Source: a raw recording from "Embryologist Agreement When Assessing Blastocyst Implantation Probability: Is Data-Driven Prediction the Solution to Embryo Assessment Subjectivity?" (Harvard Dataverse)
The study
The deposit holds 143 time-lapse recordings, each of one human IVF embryo. Its spreadsheets show that embryologists and a model graded the videos for implantation probability, and that three embryologists gave morphology (Gardner) scores. There are no treatment or control groups.

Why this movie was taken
It is one recording of the collection, not chosen for any event, so it may be uneventful. One living embryo lies in a round microwell of a time-lapse incubator (EmbryoScope-type, inferred); the large ring is the well wall. Grey is label-free transmitted light at one focal plane; there is no fluorescent marker. The 577 frames are about 15 min apart, from 0.7 h to 145.1 h on the instrument's clock (zero not stated; inferred: insemination). Frame 100 = 25.5 h, 200 = 50.5 h, 300 = 75.6 h, 400 = 100.7 h, 500 = 125.9 h. No treatment is recorded; insemination method, culture conditions and pixel size are unknown. The movie comes from compressed video, shrunk to 360 px, with corner labels blanked, one fixed contrast and no registration. Abrupt whole-field changes of position, focus or brightness are probably from the instrument or dish handling.
Question the movie can be used to answer: what visible changes does this embryo undergo during the recording, and when?

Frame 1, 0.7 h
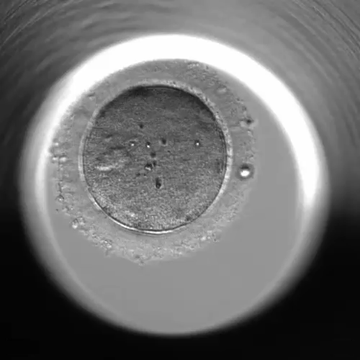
The system is a single human egg, just inseminated if the clock starts there, carrying the stored maternal RNA, proteins and mitochondria that will run its first days. The zona pellucida, a glycoprotein coat, surrounds it as the broad pale band. The zona's rough outer edge carries small granules and one refractile droplet, probably remnants of cumulus cells or their matrix, though attached sperm cannot be excluded.

In human eggs generally, sperm entry triggers calcium oscillations, completion of meiosis II, release of the second polar body and formation of two pronuclei. Cleavage then divides the cytoplasm without growth, the embryonic genome takes over at around four to eight cells, and compaction and a blastocyst may follow by days 5 to 6. The recording tests which of these steps this embryo reaches, and when.

At 0.7 h the egg is one undivided cell. Its granular cytoplasm nearly fills the zona, leaving only a narrow perivitelline rim. No pronucleus is visible, as expected this early, so fertilization can be neither confirmed nor excluded. I cannot identify a polar body in this focal plane. The scattered dark and refractile specks over the cytoplasm are probably lipid-rich or lipofuscin-like inclusions, though some could lie on the surface.

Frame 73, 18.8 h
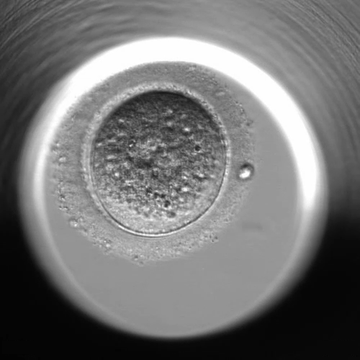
The egg is reorganizing its cytoplasm without dividing. The cell shrinks by about 5% in diameter, nearly all of it by 6.7 h and fastest from 3.7 h on, widening the perivitelline space unevenly. In other eggs, contraction and cortical granule release accompany activation, but shrinkage alone does not prove activation here.

The fine cytoplasm coarsens steadily from about 4 h, clumps are plain by 9.7 h, and the texture keeps coarsening to 18.8 h. By 12.7 h a smoother cortical zone appears on one side, and it is clearer at 15.7 and 18.8 h. Organelles, probably mitochondria and ER, seem to be clustering and withdrawing inward. In human zygotes such a halo is taken as a sign that microtubules are carrying organelles toward the centre (PMC8620661), but an aging or parthenogenetically activated egg could also do this. The dark inclusions change their relative positions, especially between 3.7 and 6.7 h, which favours their lying within moving cytoplasm, though cell rotation may contribute.

At 18.8 h, when paired pronuclei are plain in another embryo of this collection, this egg shows only vague central pale patches. A second polar body is not identifiable either. Coarse cytoplasm or the single focal plane could hide them, so fertilization remains unconfirmed.

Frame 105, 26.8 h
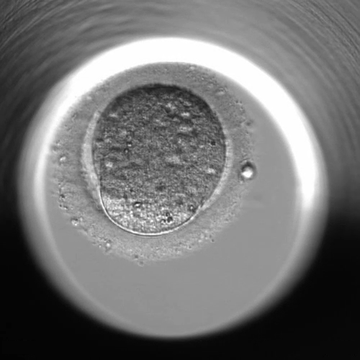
The cell appears to be entering its first division. Its smooth cortical zone persists through 22.8 h, fills with granules by 24.0 h and is gone by 25.5 h, when the cytoplasm is finely and almost evenly granular. Organelles held inward have evidently spread back to the cortex, and dark inclusions now lie close to the edge there. In human zygotes, this halo typically fades around pronuclear breakdown, as the interphase microtubule array is replaced by a spindle.

Between 25.5 and 26.8 h the rounded cell lengthens, pushing one end into the perivitelline space while its flanks draw away from the zona and flatten toward the opposite, narrower end. Spindle elongation and an actomyosin ring could produce this, so cytokinesis is probably starting, but no furrow yet separates two cells.

The sequence favours an activated, cycling egg over a passively aging one. I never resolved pronuclei, only vague central pale patches that fade by 25.5 h, so parthenogenetic activation remains possible.

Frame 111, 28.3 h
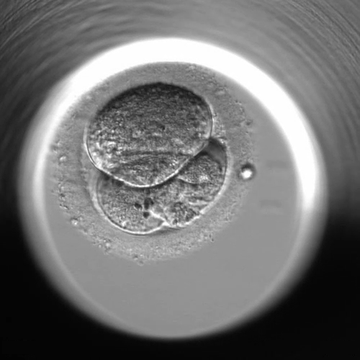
The embryo completes a first cleavage, but one daughter then loses its rounded form, so this may not be a simple two-cell division. By 27.0 h a cleft marks off the narrower end, and by 27.5 h it spans the embryo, leaving two broad cells. An actomyosin ring closing between separating chromosome sets probably drives this.

The upper daughter stays smooth and rounds up, overlapping its neighbour. From 27.8 h the lower one bulges on one side, pushing out a clear, organelle-poor bleb. A second indentation deepens, and by 28.3 h it looks like two lobes with smaller fragments between.

This could be direct cleavage into three cells, which in other human embryos often reflects a multipolar spindle and missegregated chromosomes. It could also be cortical blebbing and fragmentation that later resolves. I see no nuclei or complete boundary between the lobes, so whether they persist as separate cells should help decide. Cleavage confirms an activated egg, not fertilization.

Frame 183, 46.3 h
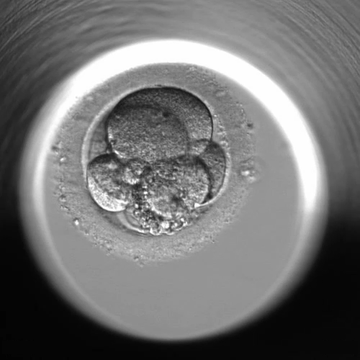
The embryo passes through one interphase and a second, uneven round of cleavage. By 29.3 h the two lower lobes are separated by a boundary with a small fragment wedged in it, and they stay apart into the next division. This strengthens the case for direct cleavage of the zygote into three unequal cells, though chromosome inheritance is unknown.

From 29.3 to 38.3 h the large upper cell holds several small pale spots. They may be multiple small nuclei, which would fit missegregation, but they last until about 15 min before the cell furrows, late for intact nuclear envelopes. When the cell draws back at 38.6 h, a small round body is left in the perivitelline space where a pale spot had been, so at least one spot may have been a polar body or fragment overlapping the cell.

The upper cell cleaves at 38.6 to 39.3 h, with furrows that briefly outline three lobes; two large overlapping cells are clear afterwards. One lower cell rounds up, gains a straight furrow at 39.6 to 39.8 h and has divided by 40.3 h. I count about five cells; a sixth could be hidden. Small fragments, probably cytoplasm pinched off during unstable cytokinesis, collect at the lower pole. Little changes from 43.3 to 46.3 h, consistent with another interphase.

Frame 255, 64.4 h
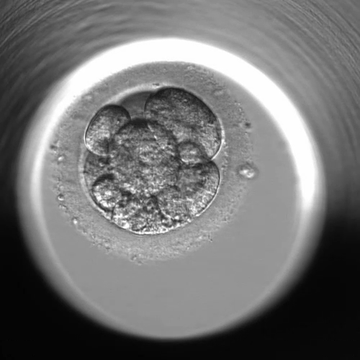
The embryo completes another round of cleavage and then settles into a crowded, uneven interphase. The lower cells and fragments shift from about 52 h and spread into the free space at the lower pole, and a cell on the lower flank appears to split at 52.6 to 53.1 h. The two large upper cells hold their outlines until 54.3 h. By 54.9 h both have been replaced by several smaller ones, so they divided almost together, roughly 16 h after their previous division. I count about eight to ten bodies, but overlap makes it hard to tell small cells from fragments.

From 55.4 to 58.4 h the cells rearrange, and two central outlines give way to one large rounded one. Sliding over each other is likeliest, because faint lines still cross this body at 61 to 64 h; reversed cleavage or fusion cannot be excluded.

By 61.4 to 64.4 h some inner boundaries soften, perhaps as E-cadherin contacts begin to strengthen, but the outer cells still bulge separately, so the embryo has not compacted. In human embryos generally, the embryonic genome is taking over around this stage; nothing here reports it directly.

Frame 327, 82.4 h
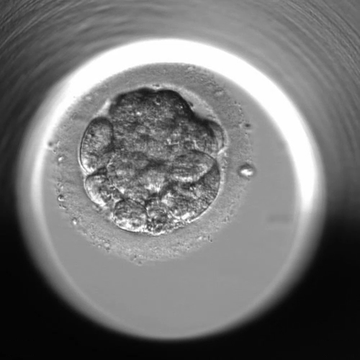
The embryo alternates adhesion with division and is beginning, unevenly, to compact. From 67.4 to 73.4 h the central and lower cells flatten together and their boundaries blur, leaving a nearly continuous mass. In human embryos, E-cadherin contacts and cortical actomyosin tension drive such flattening; overlap in one focal plane may exaggerate it.

The large upper cell stays distinct and is rounder and sharply outlined by 76.4 h, yet it remains whole until 78.7 h. That is long for mitotic rounding alone, so loosening of its contacts probably contributes. From 78.9 to 79.4 h several smaller cells take its place, so it divided then. It can be followed undivided from about 55 h, so its cycle lasted close to 24 h, longer than the roughly 16 h before it. Boundaries elsewhere also sharpen, as expected if cells loosen contacts to divide.

By 82.4 h the upper cells share a smoother, continuous outline as adhesion resumes. One oval cell beside them keeps its own outline throughout, apparently without dividing, and several lower bodies remain separate. Compaction is therefore partial; whether these are slow, abnormal or anucleate cells cannot be told here.

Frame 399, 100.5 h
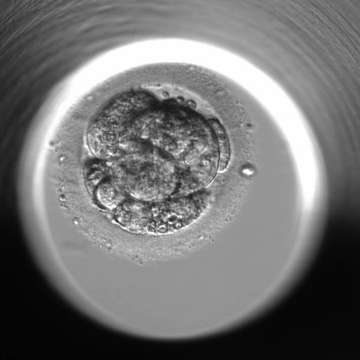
The embryo compacts only part of its cell population, leaving many cells and fragments outside. At 85.4 h its centre still has several bulging lobes. By 88.4 h the lower two have merged into one smooth-edged mass, and the boundaries inside it have largely vanished. Junctions and cortical tension probably pull these cells together, though fusion cannot be excluded.

The mass stays coherent through 91.5 h, but from 94.5 h its border becomes lobed again, and by 99 to 100.5 h a deep boundary separates two large domains. Renewed division or partial decompaction could explain this. A separate upper body also becomes more prominent up to 97.5 h, perhaps partly through rearrangement.

Excluded material remains in the periphery. One small round cell is flattened against the zona, probably squeezed by the mass, while the lower bodies become increasingly vesicular, suggesting vacuolation or degeneration. Small vesicles collect in the upper perivitelline space from 94.5 h. From about 99 h a narrow pale crescent shows beneath the mass's outer wall, next to the flattened cell, and comes and goes through 100.5 h. It is probably the first fluid between cells, though a vacuole or overlap could look similar.

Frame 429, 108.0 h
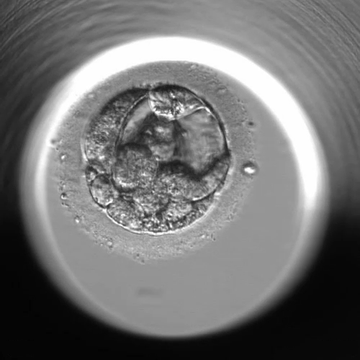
The embryo begins to cavitate, so its compacted mass has become a sealed, fluid-pumping epithelium, at least in part. The pale crescent beneath the mass's outer wall is an unmistakable clear pocket by 101.7 h and widens to 104.0 h as the wall smooths and thins. In mammalian embryos, trophectoderm Na+/K+-ATPase drives salt and water inward while tight junctions hold them there. This argues against lasting decompaction.

From 104.5 h the first pocket is crowded out while a space opens on the opposite side, large by 105.5 h; rotation or shifting inner cells could explain the switch. Between 106.0 and 106.7 h the embryo has its first collapse: the clear space nearly vanishes, the mass pulls away from part of the zona, and the excluded cells bulge. Rotation cannot explain that, so fluid probably leaked out, perhaps with wall contraction. Refilling starts by 107.0 h, and by 108.0 h two broad spaces flank a central column of cells.

The growing mass squeezes the large excluded upper cell into a crescent against the zona, and the small peripheral cell is no longer distinct at 108.0 h. Lower cells and fragments remain outside. No inner cell mass can be assigned yet.

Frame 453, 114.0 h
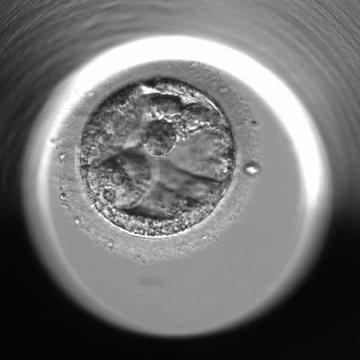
The embryo is now a blastocyst that inflates, collapses and reinflates. By 109.0 h the spaces beside the central cells lie within one large oval outline, still crossed by cells and thin strands, and their pressure flattens the excluded cells into a granular rim against the zona. Between 110.0 and 110.3 h, a single 15 min interval, almost the whole cavity is lost: the inner cells crowd together, the mass pulls away from part of the zona and the rim cells bulge, so pressure was holding them flat.

Refilling is far slower. The wall pushes out again from 110.5 h, small clear pockets show by 111.0 h, and the cavity is extensive only by 113.0 to 114.0 h. Fast loss followed by gradual recovery fits fluid escaping through briefly opened junctions, perhaps as cells divide or contract, then ion pumping after resealing. By 114.0 h the embryo fills the zona and has stretched it by about 6% since 108.0 h.

A rounded cell or cluster projects from the upper wall, and a larger mass bulges from the opposite side. Either could contain inner cell mass, but no compact one is established. Lines across the cavity may be cytoplasmic strands or wall-cell borders.

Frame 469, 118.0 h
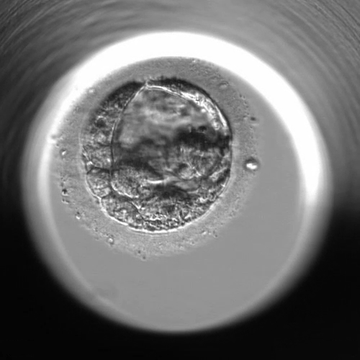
The blastocyst finishes one inflation, then deflates in abrupt steps. Up to 115.5 h it stretches the zona to about 10% wider than at 108.0 h, holding the excluded cells as a thin rim. Between 115.8 and 116.3 h its wall draws in, the excluded cells spring back along the lower pole and flank, and the zona recoils by about 6%. The loss is as sudden as the one at 110 h but leaves a substantial cavity. Part of the width returns by 117.8 h, then the zona narrows again by 118.0 h, when a smooth, sharp boundary separates the cavity from a thicker layer of rounded cells. These are probably the excluded cells, though some could be thick trophectoderm. Sudden drops between slower gains suggest a seal that gives way repeatedly, perhaps helped by wall contraction, rather than a steady slow leak.

The upper cluster rounds into a multicellular knot by 115.3 h and shifts along the wall to the opposite flank from the thickened rim by 116.8 h. Rotation of the blastocyst inside its rim could carry it there, but active cell movement is possible. It is now the better inner cell mass candidate, though by 118.0 h its outline is too blurred to assign.

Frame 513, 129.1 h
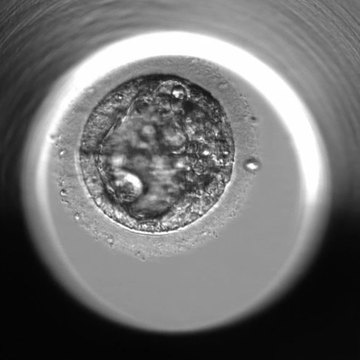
The blastocyst cannot hold its pressure for long: it collapses almost completely twice and refills each time. After 118.0 h it first regains volume, loses part of it abruptly at 119.3 h, and recovers again to 120.8 h. Within the next 15 min the wall pulls away from part of the zona, and the embryo stays small, a dense ball by 123.5 h. The excluded cells bulge around it, then flatten as a clear cavity returns by 125.0 h, confirming that they lie outside the epithelium. That cavity shrinks in stages from 125.3 h, is gone by 127.1 to 127.6 h, and is large again by 129.1 h, when the embryo refills the zona.

Such refilling implies that trophectoderm pumping and resealing still work, while junctions probably open repeatedly, perhaps under contraction or during division. In other human cohorts, collapse has been associated with lower pregnancy and euploidy rates, and repeated collapse with lower live birth (PMC10546075); this movie cannot test that.

From 119.0 to 121.0 h the knot is a compact, multicellular body against the wall, the best inner cell mass view so far, but collapse then obscures it. At 129.1 h many small rounded bodies crowd that flank, and opposite them a refractile dome, overlapped by a small granular cell, projects into the cavity.

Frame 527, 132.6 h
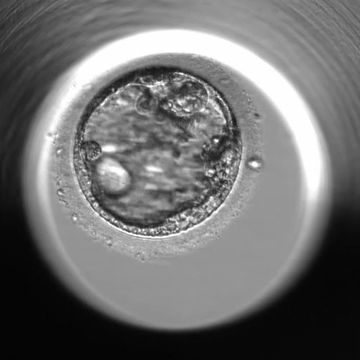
The blastocyst is inflating well beyond its size at 129.1 h, so for now trophectoderm pumping outpaces leakage. By 130.3 h the cavity has widened and pressed most of the excluded cells into a thin rim. After a brief, shallow sag around 131.3 h, when the wall buckles and the rim thickens, it swells again. By 132.6 h the space inside the zona is about 7% wider than at 129.1 h and the zona is thinner, probably from pressure.

The bodies crowding one flank separate as the wall expands. One group gathers into a compact, smooth-edged cluster on the upper wall by 132.1 to 132.6 h, now the best inner cell mass candidate, though small; a darker granular group stays on the flank. The small granular cell that overlapped the refractile dome slides along the opposite wall, against the drift of the cells facing it, so rotation in the focal plane alone cannot explain both. The dome itself stays in place, smooth and bright; it may be a fluid-filled vesicle or swollen wall cell.

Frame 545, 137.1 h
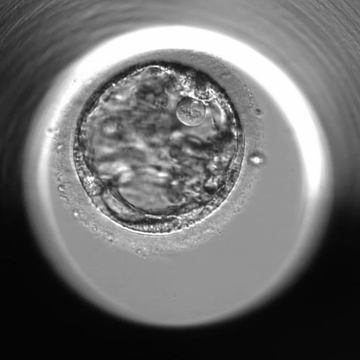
The blastocyst goes through another leak-and-refill cycle, but keeps part of its cavity. It swells slightly until 132.8 h, then the wall pulls inward within a quarter hour, and by 133.6 h the excluded cells have thickened into a broad rim. The zona recoils by about 8%, so it had been stretched elastically. It stays narrow until about 135.6 h, with rounded cells crowding the upper half near 134.8 h. By 137.1 h the zona is stretched again as far as before, so trophectoderm pumping and resealing still work.

The refractile dome stays on the wall through 136.8 h, which favours a self-contained vesicle or swollen cell. At 137.1 h only a dimmer, blurred bright patch marks its place, so it has probably moved out of focus rather than burst. A clear, lens-shaped compartment has opened in the nearby rim since about 136.6 h.

The compact upper cluster does not survive as a recognizable unit, weakening it as an inner cell mass candidate. A round, granular cell emerges below that region by 135.1 to 135.3 h and projects into the cavity from the upper flank at 137.1 h; it could be mitotic or being shed. The small granular cell remains near the opposite wall throughout.

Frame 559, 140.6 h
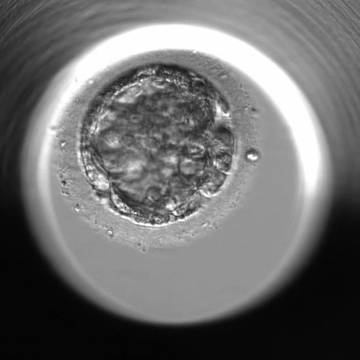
The blastocyst loses pressure again, in steps rather than one complete collapse, so leakage is outpacing trophectoderm pumping. By 137.6 h the wall has drawn in, the excluded rim has thickened and the zona has recoiled by 4 to 5%, and it drops again at 138.6 h. The zona then regains about 5% by 139.6 h, so pumping continues, but the gain is lost by 140.1 h. By 140.6 h the zona's inner width is about 9% below its 137.1 h value. The wall has pulled away from one flank, where several excluded cells round up in the freed space, while rounded bodies crowd the cavity. A local leak or uneven contraction of the wall could explain this asymmetry.

The round granular cell stays against the wall through 138.3 h, and a round body of similar size is there again at 139.1 to 139.6 h, probably the same cell slightly out of focus. Remaining whole for over 4 h since about 135 h argues against ordinary mitosis; shedding or swelling is possible but not established. The small granular cell on the opposite wall drifts in and out of focus and is sharp again at 139.3 to 139.6 h, still undivided. No compact inner cell mass can be identified.

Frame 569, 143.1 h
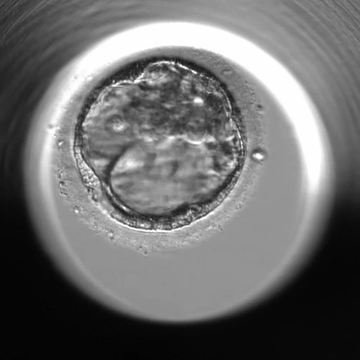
The blastocyst reverses its pressure loss and inflates strongly, so its trophectoderm can still reseal and pump late in the recording. The switch is not clean: the wall moves outward by 141.1 h, then pulls back at 141.3 h, reopening the gap where a dark excluded cell rounds up. By 141.8 h the wall has closed that gap and flattened those cells, before the zona widens appreciably. Wall relaxation may add to pumping in this fast phase. The zona then stretches to about 11% wider than at 140.6 h, roughly its 137.1 h size or slightly more.

From 141.8 h a smooth, curved ridge extends from one flank into the cavity, persisting and lengthening through 143.1 h. It could be a wall infolding or a border between partly separate fluid compartments.

By 143.1 h a clear cavity fills the lower half, below a broad, granular cell layer. This could include inner cell mass, but overlapping wall cells are equally plausible. A small round body near one flank persists throughout without visible division.

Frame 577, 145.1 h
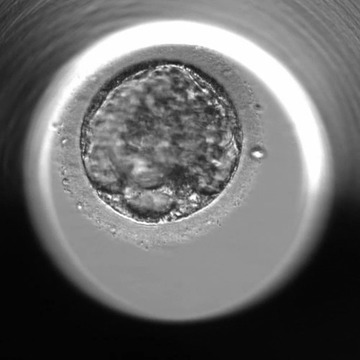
The blastocyst loses pressure once more and ends the recording partly collapsed, so its trophectoderm never holds a lasting seal. It is still inflated at 143.3 h, but by 143.8 h the lower cavity has shrunk, excluded cells have rounded up beneath it and the zona has recoiled by about 5%. Emptying continues to 144.3 h with little further recoil.

The loss is uneven: the lower wall retracts while the upper wall stays near the zona. A sharp cleft appears where the curved ridge met the wall, favouring an infolding there, although separate compartments remain possible.

By 144.8 to 145.1 h the wall is smoother and a granular mass fills most of the zona, perhaps early refilling, but no clear large cavity returns. A pale oval body at the lower pole could be a swollen excluded cell, a vesicle or a remnant of the lower compartment.

The embryo thus reached a cavitating blastocyst through irregular cleavage and partial compaction, with repeated collapses. It has not hatched, and no inner cell mass is established.

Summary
A human embryo first divides stored egg cytoplasm into cells, then joins them by adhesion into an epithelium that pumps fluid inward. Here the egg shrank slightly by 6.7 h and reorganized its cytoplasm, with a smooth cortical zone from about 12.7 h that was gone by 25.5 h. It cleaved from about 26.8 to 28.3 h, probably directly into three unequal cells. Further clear divisions fell at 38.6 to 40.3 h, 54.3 to 54.9 h and 78.7 to 79.4 h, so the followed large cells took roughly 16 h and then almost 24 h per cycle. Fragments collected at the lower pole.

Adhesion blurred cell borders from 67 h, and a partial compacted mass formed by 88 h, leaving cells and fragments outside. Fluid probably appeared from about 99 h and certainly by 101.7 h, and the first collapse came at 106.0 to 106.7 h. The blastocyst then repeatedly lost and regained fluid, stretching the zona when full and letting it recoil when emptied. Losses were often abrupt, within 15 to 30 min, and major refills took one to several hours. This fits trophectoderm pumping against junctions that leak and reseal, perhaps with wall contraction. It ended at 145.1 h partly collapsed and unhatched.

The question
The movie answers the question partly. It clearly shows a first cleavage (27.0 to 28.3 h), uneven multicellular stages with fragments (46.3 h), partial compaction (88.4 h), cavitation (99 to 109 h), an expanded cavity with a stretched, thinned zona (widest near 132.8, 137.2 and 143.5 h, about 15% or more above its 108 h width), and partial collapse at the end (144.3 to 145.1 h). Major cavity losses reach low points near 106.7, 110.3, 116.3, 123.5, 127.6, 134, 141 and 144.4 h; those at 116.3, 134, 141 and 144.4 h are partial.

It does not settle fertilization, because I resolved no paired pronuclei or second polar body. Later cell counts, the three-way first cleavage and the inner cell mass also stay uncertain, because cells overlap in one focal plane. Implantation potential cannot be judged from it.

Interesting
1. The embryo made a blastocyst after a probable three-way cleavage, and cells stayed outside it. In other human embryos, cells excluded from blastocysts often carried genome loss of the kind left by tripolar mitosis (PMC5575028). I could not trace the excluded cells here to the early lower lobes, so my confidence is low. Chromosome-labelled live imaging with lineage tracing, then sequencing excluded and incorporated cells separately, would test it.

2. The excluded cells flatten as the cavity fills and round up as it empties, so they and the zona work as a natural pressure gauge, and that gauge often falls much faster than it rises. I am confident of the coupling and the asymmetry, less so of their cause. Tracking zona width, volume and junctions together, with myosin or Na+/K+-ATPase inhibition in donated embryos, could separate leakage, contraction and pumping.

3. The cell clusters formed, shifted and dispersed, the most convincing one lasting about 2 h near 119 to 121 h, so no lasting inner cell mass appeared. It may be absent, small or simply out of focus; confidence is low. Multi-plane imaging and endpoint NANOG, SOX17 and GATA3 staining would decide.

